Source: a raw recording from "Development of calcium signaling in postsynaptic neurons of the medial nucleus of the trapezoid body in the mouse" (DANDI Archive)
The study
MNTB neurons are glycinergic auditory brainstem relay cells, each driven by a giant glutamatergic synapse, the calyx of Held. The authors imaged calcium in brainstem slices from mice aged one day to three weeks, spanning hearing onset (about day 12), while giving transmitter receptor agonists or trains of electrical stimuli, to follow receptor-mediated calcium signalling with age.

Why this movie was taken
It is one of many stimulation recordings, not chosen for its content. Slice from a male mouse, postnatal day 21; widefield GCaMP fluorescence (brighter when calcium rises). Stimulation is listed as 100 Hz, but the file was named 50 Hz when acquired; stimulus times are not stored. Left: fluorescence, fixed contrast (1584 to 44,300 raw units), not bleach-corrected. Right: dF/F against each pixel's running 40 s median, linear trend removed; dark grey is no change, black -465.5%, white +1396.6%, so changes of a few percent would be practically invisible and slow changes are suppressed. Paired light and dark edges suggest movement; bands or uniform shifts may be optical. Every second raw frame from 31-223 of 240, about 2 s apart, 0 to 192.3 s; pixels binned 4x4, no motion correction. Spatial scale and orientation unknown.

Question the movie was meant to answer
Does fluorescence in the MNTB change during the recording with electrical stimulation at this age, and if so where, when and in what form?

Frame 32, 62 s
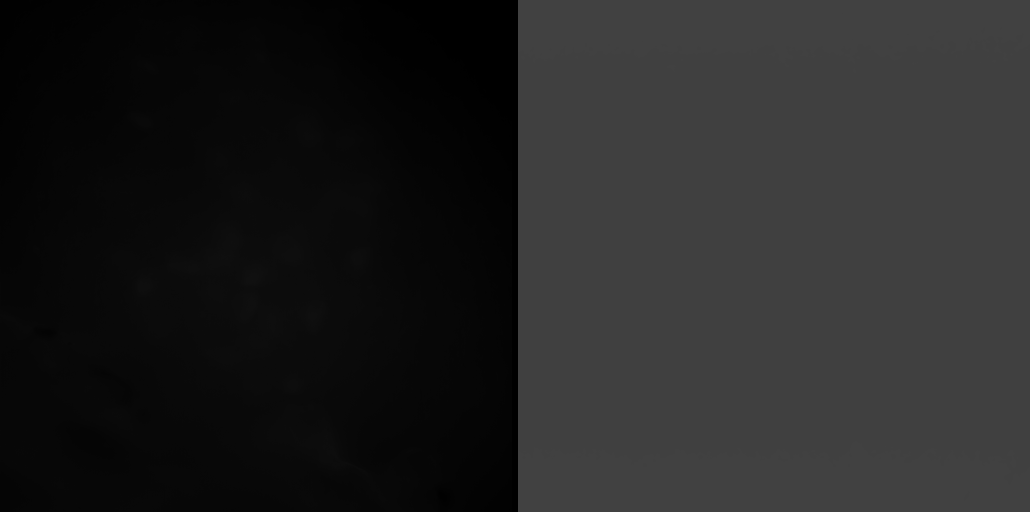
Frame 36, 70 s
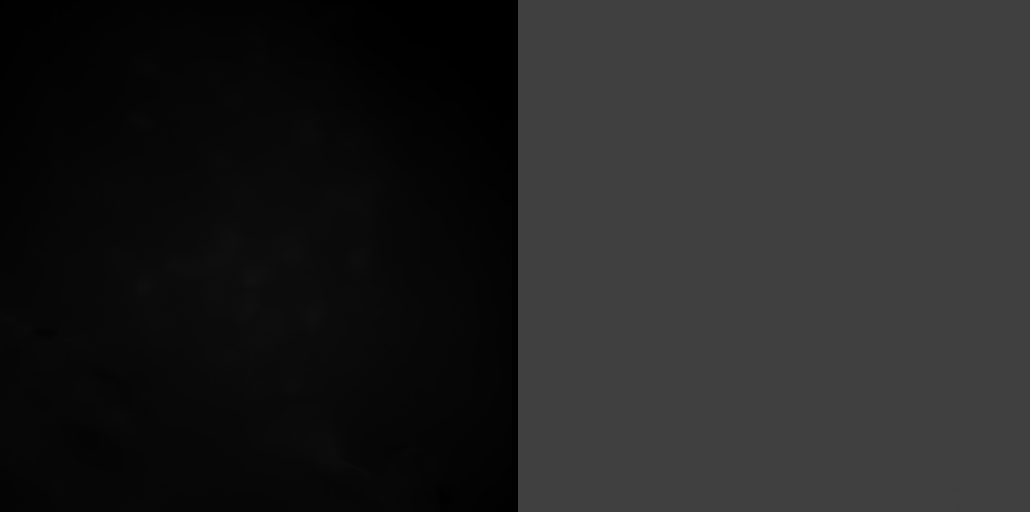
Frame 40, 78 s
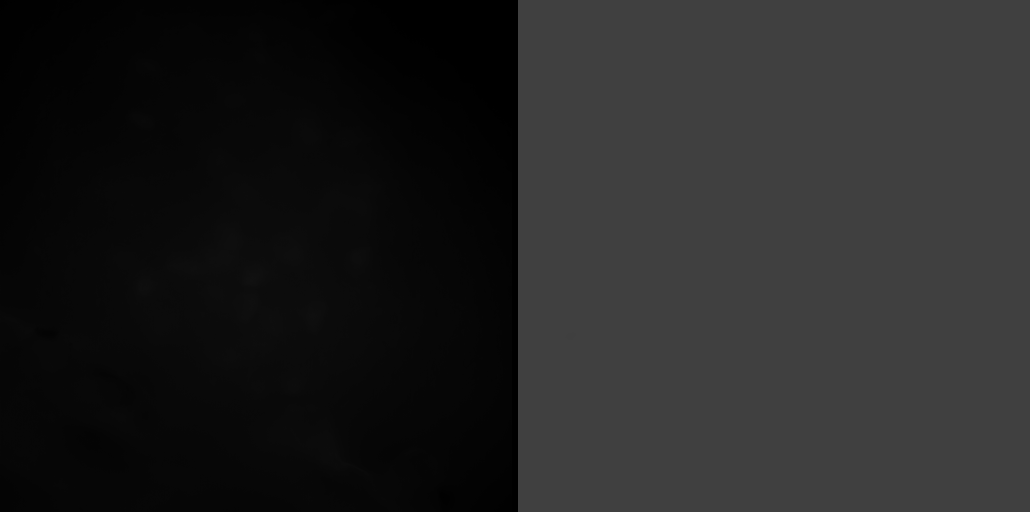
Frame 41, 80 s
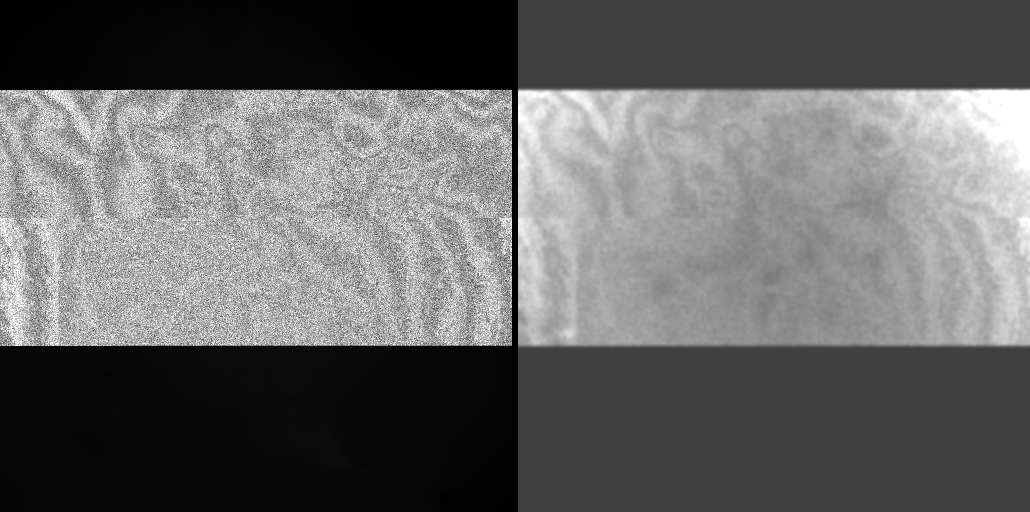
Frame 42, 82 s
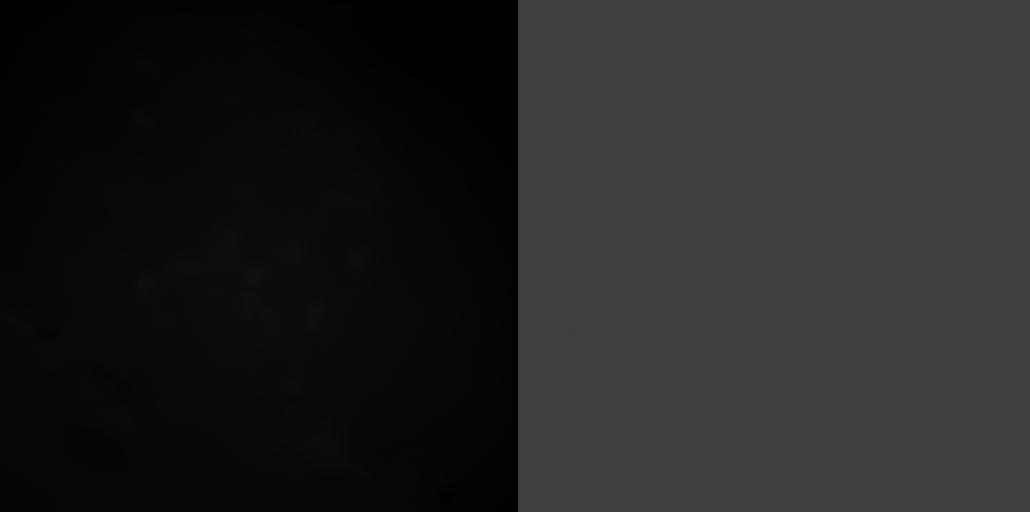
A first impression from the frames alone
The 80 s burst looks like byte-misaligned image data, so the cells' record beneath may be recoverable. Seen: the band covers about half the rows and a seam splits it into two similar blocks. Its swirling fringes are crowded near the dimmer sides, where fluorescence falls off steeply, and wash out in the bright, flatter centre. The notes measured a mean about 10-15 times rest and neighbour-to-neighbour scatter about 200 times rest. Inference: if two-byte pixels were read one byte out of step, the low byte would be multiplied by 256 and wrap round. A smooth tissue image would then become contour-like fringes with scatter near 256-fold, a mean near mid-range, and a washed-out pattern where photon noise spans a full wrap. This explains features that note 7 left unexplained, and it challenges that note's claim that the band holds no usable record. Undoing the shift could show whether the MNTB somata responded in this sample, which is otherwise a blind spot.

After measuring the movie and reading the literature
A bright band made by misread file data
The bright striped band in one frame behaves like about 4 MiB of image data read one byte out of step, but its upper half does not match the tissue that should be there and its lower half is doubtful, so the cells' record at that moment is probably not recoverable.

Two limits come first. The decisive test, shifting the bytes back in the unbinned frame, could not be run. And of the two halves of the band, only the upper one is clearly shown not to be this tissue in place.

The biological question is whether the MNTB somata responded at 80 s, beneath the bright band. The first reader proposed that the band is the same tissue read one byte out of step.

The band is a data fault, not light or calcium. It occurs in one of 97 frames and in none of 478 frames of five other movies. It begins and ends in mid-row at the same column, spans 1024 raw rows (4 MiB at two bytes per pixel, inferred) and has its seam half way. The centre has mean 32,642 and SD 4757, where uniform bytes times 256 predict about 32,640 and 4730. Coherent fringes and rings point to a wrapped image rather than random bytes. Byte misalignment is therefore well supported, though a byte swap would look the same. Binning, excerpting and smoothing did not make it: a single raw row is corrupted within a binned row, so the fault precedes binning. Whether it arose at acquisition, copying, conversion or decoding is unknown.

In-place recovery fails for the upper block. Its fringes agree with local contours at -0.06, inside the null. In-place simulations through the same 8-bit display recover 0.61-0.93. The camera gain these simulations need was measured at 0.45-0.49 e/count. Rings in the block do not lie on this field's cells.

The lower block is mixed. Agreement of 0.445 exceeds the 95% null, though not its maximum (0.504), and exceeds four foreign movies (0.08-0.30). Against it, correlation is 0.030 where 0.099 is expected, the 256-count period is not preferred and fringes are stronger than this brightness should give. Similar illumination fall-off may explain the agreement. No displacement of this field beat mirrored nulls.

The reader's refutation criterion, fringes not following neighbouring contours, is thus met for one block of two. That both blocks came from other image data is inference; the source is untested.

The cells can be judged only from frames 40 and 42. Six of six measured somata in the band differed by about 0.3% or less between them, relative to background; one brightened slowly, reaching 3.8% at frame 62. This speaks against a large response outlasting the gap, not against a transient shorter than about 2 s.

The nearest paper opened, PMC13679670, describes the camera and stacks but not this fault in the passages read. What remains is a quality-control note: exclude frame 41.

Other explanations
1. In-place one-byte shift, recoverable (the first reader). For: byte statistics; lower right third parallel to local contours (0.745, simulated 0.619). Against: all the upper-block tests; rings there do not fall on local cells; in the lower right the 256-count period explains 0.7% of variance against 1.7% simulated, with the best fit at the edge of the scan (period 540). About 3% upper, 20-25% lower. Similar illumination fall-off could give the lower match.
2. This field, displaced or from another frame. Against: no displacement beats mirrored nulls by phase or orientation (lower 0.583 vs nulls up to 0.572), while a displaced simulated control was found exactly. The nulls were only three mirrorings. About 10%.
3. Byte-order swap rather than shift: indistinguishable at 4x4 binning; the two predict the same fringes. Included within the 90%; on its own about 7%.
4. Stimulus flash or optical interference. Against: mid-row edges, 2 MiB-sized blocks, scatter 200-fold. Under 1%.
5. Calcium response. Against: the same. Under 0.1%.
6. Random or compressed bytes. They would give the same mean and SD, but not coherent fringes and rings. About 1%.

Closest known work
Nearest paper opened (in passages): PMC13679670, same dataset, camera and protocol; it does not report this frame in the passages read. Not opened, abstracts only: PMC9188588 (sCMOS artefacts in Micro-Manager/Fiji, but pixel-to-pixel sensor variation, not misplaced blocks) and PMC4657957 (phase unwrapping: a quantity known modulo a period, different cause). Searches in checks found no paper on this fault. What is left as new is only a quality-control note on one file; block and byte misreads are a familiar kind of error from general knowledge, which I did not test in print.

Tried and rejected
First reference from 17 frames gave patchy contours; candidate matches (upper +184/-133, lower +62/-12) did not beat mirrored nulls with the 96-frame reference.
Orientation 0.679 for a rolled reference came from the band border inside the window; it vanished with cropped windows, so a check's orientation values for the observed band, and its simulated ones, are not used.
Power depends on gain: at 0.24 e/count an in-place shift would be nearly undetectable in the lower block (0.02) and weak in the upper (0.30). The measured 0.45-0.49 removes this worry for the upper block; one brighter movie gave a slope of 1.59 (about 0.63 e/count), which would only raise power. With 100 counts of reference error the lower simulation drops to 0.21, but measured error is 17-27.
Matching to the other movies gave no convincing source; other6's orientation scan returned no value.
A vertical wrap seam near column 90 in the upper block is weak (1.99 times median, and nearby columns score alike).
Soma values were not extracted from the band.

